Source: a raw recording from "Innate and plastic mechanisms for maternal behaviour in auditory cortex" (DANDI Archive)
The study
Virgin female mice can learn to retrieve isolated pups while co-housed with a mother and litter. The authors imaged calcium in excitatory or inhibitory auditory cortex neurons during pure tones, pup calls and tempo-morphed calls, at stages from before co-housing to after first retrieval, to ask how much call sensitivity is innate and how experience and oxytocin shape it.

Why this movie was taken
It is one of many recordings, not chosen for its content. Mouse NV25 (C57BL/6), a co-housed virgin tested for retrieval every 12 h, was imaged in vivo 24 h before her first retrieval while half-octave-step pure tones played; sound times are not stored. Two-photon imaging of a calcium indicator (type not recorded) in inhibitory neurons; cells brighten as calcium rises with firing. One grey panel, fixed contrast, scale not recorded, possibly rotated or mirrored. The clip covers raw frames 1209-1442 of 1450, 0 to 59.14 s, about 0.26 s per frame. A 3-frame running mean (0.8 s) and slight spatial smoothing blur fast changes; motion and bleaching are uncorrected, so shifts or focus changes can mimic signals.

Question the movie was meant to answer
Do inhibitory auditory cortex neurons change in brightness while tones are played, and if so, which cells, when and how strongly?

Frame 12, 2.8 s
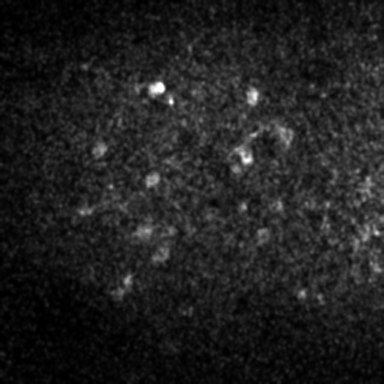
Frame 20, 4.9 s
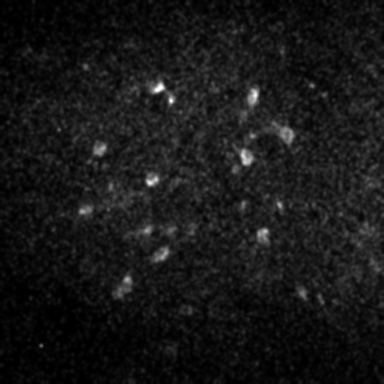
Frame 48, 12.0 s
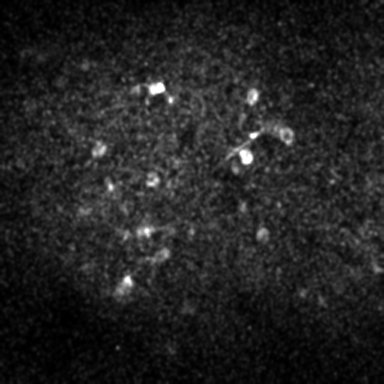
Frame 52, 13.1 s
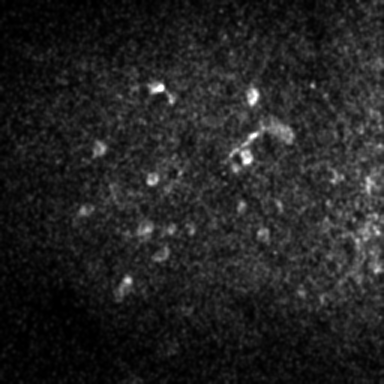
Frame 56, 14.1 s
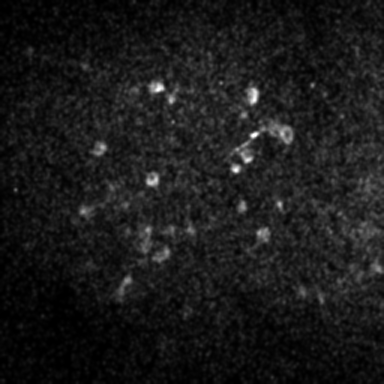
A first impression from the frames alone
Small movements repeatedly come just before the beat-linked glows. Seen: jogs or focal changes are noted near 2.3, 12.3, 22.5, 47.4-48.1 and 58.1 s, each before a glow at 2.6, 12.8, 23.0, 48.6 or 58.9 s. The jog near 19.5 s had no glow, and the one near 29.5 s followed a glow. Known: tones can evoke small body movements, and movement itself modulates auditory cortex. Inference: the mouse may be startled by a sound that begins earlier than the neural step, may anticipate a regular tone, or may move first and drive the interneurons through arousal. These make different claims about whether the glow is auditory. The beat phase was inferred from brightness and the running mean blurs order, so the lead is uncertain.

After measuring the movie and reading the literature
Small brain jogs do not reliably precede glows
The brain image really does jump by one to two pixels a few times in this recording, but a jump comes clearly before only 3 of 9 regular calcium glows, and a second recording of the same mouse does not show the pattern.

The claim that movement repeatedly comes first fails its main test: a jog clearly leads only 3 of 9 regular glows (a fourth is simultaneous), and the same mouse's other tone clip does not repeat it. The decisive checks (sound times, face video, unsmoothed frames) cannot be run.

Inhibitory neurons and surrounding neuropil brighten together on a regular clock. Nine glows begin at nearly the same phase of a 20-frame, 5.1 s cycle, and a second tone clip of this mouse has the same period. That suits tones every five seconds, but is inferred.

The jogs are real. Two tracking methods agree (r=0.97). Undoing the three-frame average shows jumps of 1.4-2.1 display pixels at raw frames 10, 49, 90 and 186, near four glows. Averaging blurs glow and motion alike, so it did not create the jogs, but order is known only to about one frame. The leads are one frame, two frames, none and about four: not a fixed delay. The jog claimed before the last glow is too weak to detect.

What the first list left out matters. The strongest glow (130) and those at 110, 150 and 169 have no clear jog first; jogs at 76 and 141 have no prompt glow. In favour of a link, movement just before onset exceeds random times (p=0.008) and survives dropping any one beat, and 4 of 9 glows with a nearby jog beats the 1.1 expected in one window (p=0.005-0.039). Against it, the result is marginal when several lags are allowed (p=0.047 and 0.056), the other five beats show nothing (p=0.73), a strict lead of 0-5 frames is not significant (p=0.11-0.17), and the six jogs are not concentrated in the cycle (p=0.50).

In the same mouse's other clip, jogs fall near 3 of 10 glows, fewer than the 4.9 expected. An excitatory clip from another mouse has extra movement around, not before, five onsets (p=0.009).

Cell shape, with lateral shift removed, does not change before onset but does after it, in both clips of this mouse. That argues against a focus shift coming first, though the index follows brightness and cannot exclude axial motion during glows.

Best reading: jogs that fall near some glows by chance (about 50%). Main rival: an occasional tone-evoked twitch, with calcium seen a frame later (about 33%). Such twitches are published: tones trigger whisking with body twitches within 67-100 ms in mice imaged in auditory cortex (PMC13326863). Anticipation, and movement driving the glow, have no support here. All this concerns nine glows in one clip of one mouse. The source paper could not be opened.

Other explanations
(1) Occasional sound-evoked twitch at tone onset, calcium appearing a frame later through indicator rise and 0.26 s frames (about 33%). For: jogs at raw frames 10, 49, 90 sit within two frames of glow onset; tones evoke whisking with body twitches at 67-100 ms (PMC13326863); the excitatory movie has movement around onset. Against: no clear jog before 110, 130, 150, 169; jog phases scattered; not repeated in rec_15980774. 
(2) Movement or arousal drives the glow (about 7%). Against: jogs at 76 and 141 have no prompt glow, and most glows have no jog. 
(3) Anticipation of a regular tone (about 2%). Only the 186 jog leads by about 1 s; no extra movement at the three empty beats. 
(4) Focus shift makes the glow (about 5%). For: cell shape changes during glows. Against: cell shape does not change before onset, and glows keep the clock without lateral jogs. Not excluded, because the shape index follows brightness. 
(5) Unresolved mixture (about 3%).

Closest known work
Nearest, PMC13326863 (passages opened): pure tones and spontaneous events trigger whisking with whole-body twitches in mice with two-photon imaging of layer 2/3 auditory cortex; whisking latency 67-100 ms. Same: tones, small movements, auditory cortex. Different: excitatory neurons, movement filmed, sound times known. Left as new: nothing established; at most the same effect beside inhibitory neurons in a co-housed virgin.
PMC9905016 (passages opened): sounds evoke small stereotyped movements; movement leads visual cortex activity by 25-50 ms. Different: visual cortex, and a lead far below one frame here.
PMC6751373 (abstract only): movement and VIP activation alter coding in mouse auditory cortex. Different: no jogs before glows in the abstract.
PMC7318612 (abstract only): axial motion artefacts in behaving-mouse multiphoton imaging; same artefact risk.

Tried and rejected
Tests the claim needs and that cannot be run: true sound onsets, face video, unsmoothed frames, axial reference stack. First shift estimate failed on a library argument, redone. Threshold onsets fired several frames early, replaced by steep-rise detection and a beat grid. First focus measure used wrong cell coordinates and was dropped; the replacement cell-shape index is confounded by brightness. Broad jog count before all 13 onsets, with a looser jog detector: 38% vs 43% by chance. Movement averaged by cycle phase: only a marginal bump at phases 8-9. The choice of nine on-beat onsets and of the -2..-1 window was post hoc, so its p values are optimistic. 3-frame averaging widens a jog but affects glow and motion alike, so it did not create the jogs; it limits order to about one frame. The clip is 234 of 1450 raw frames, so nine glows give little power.

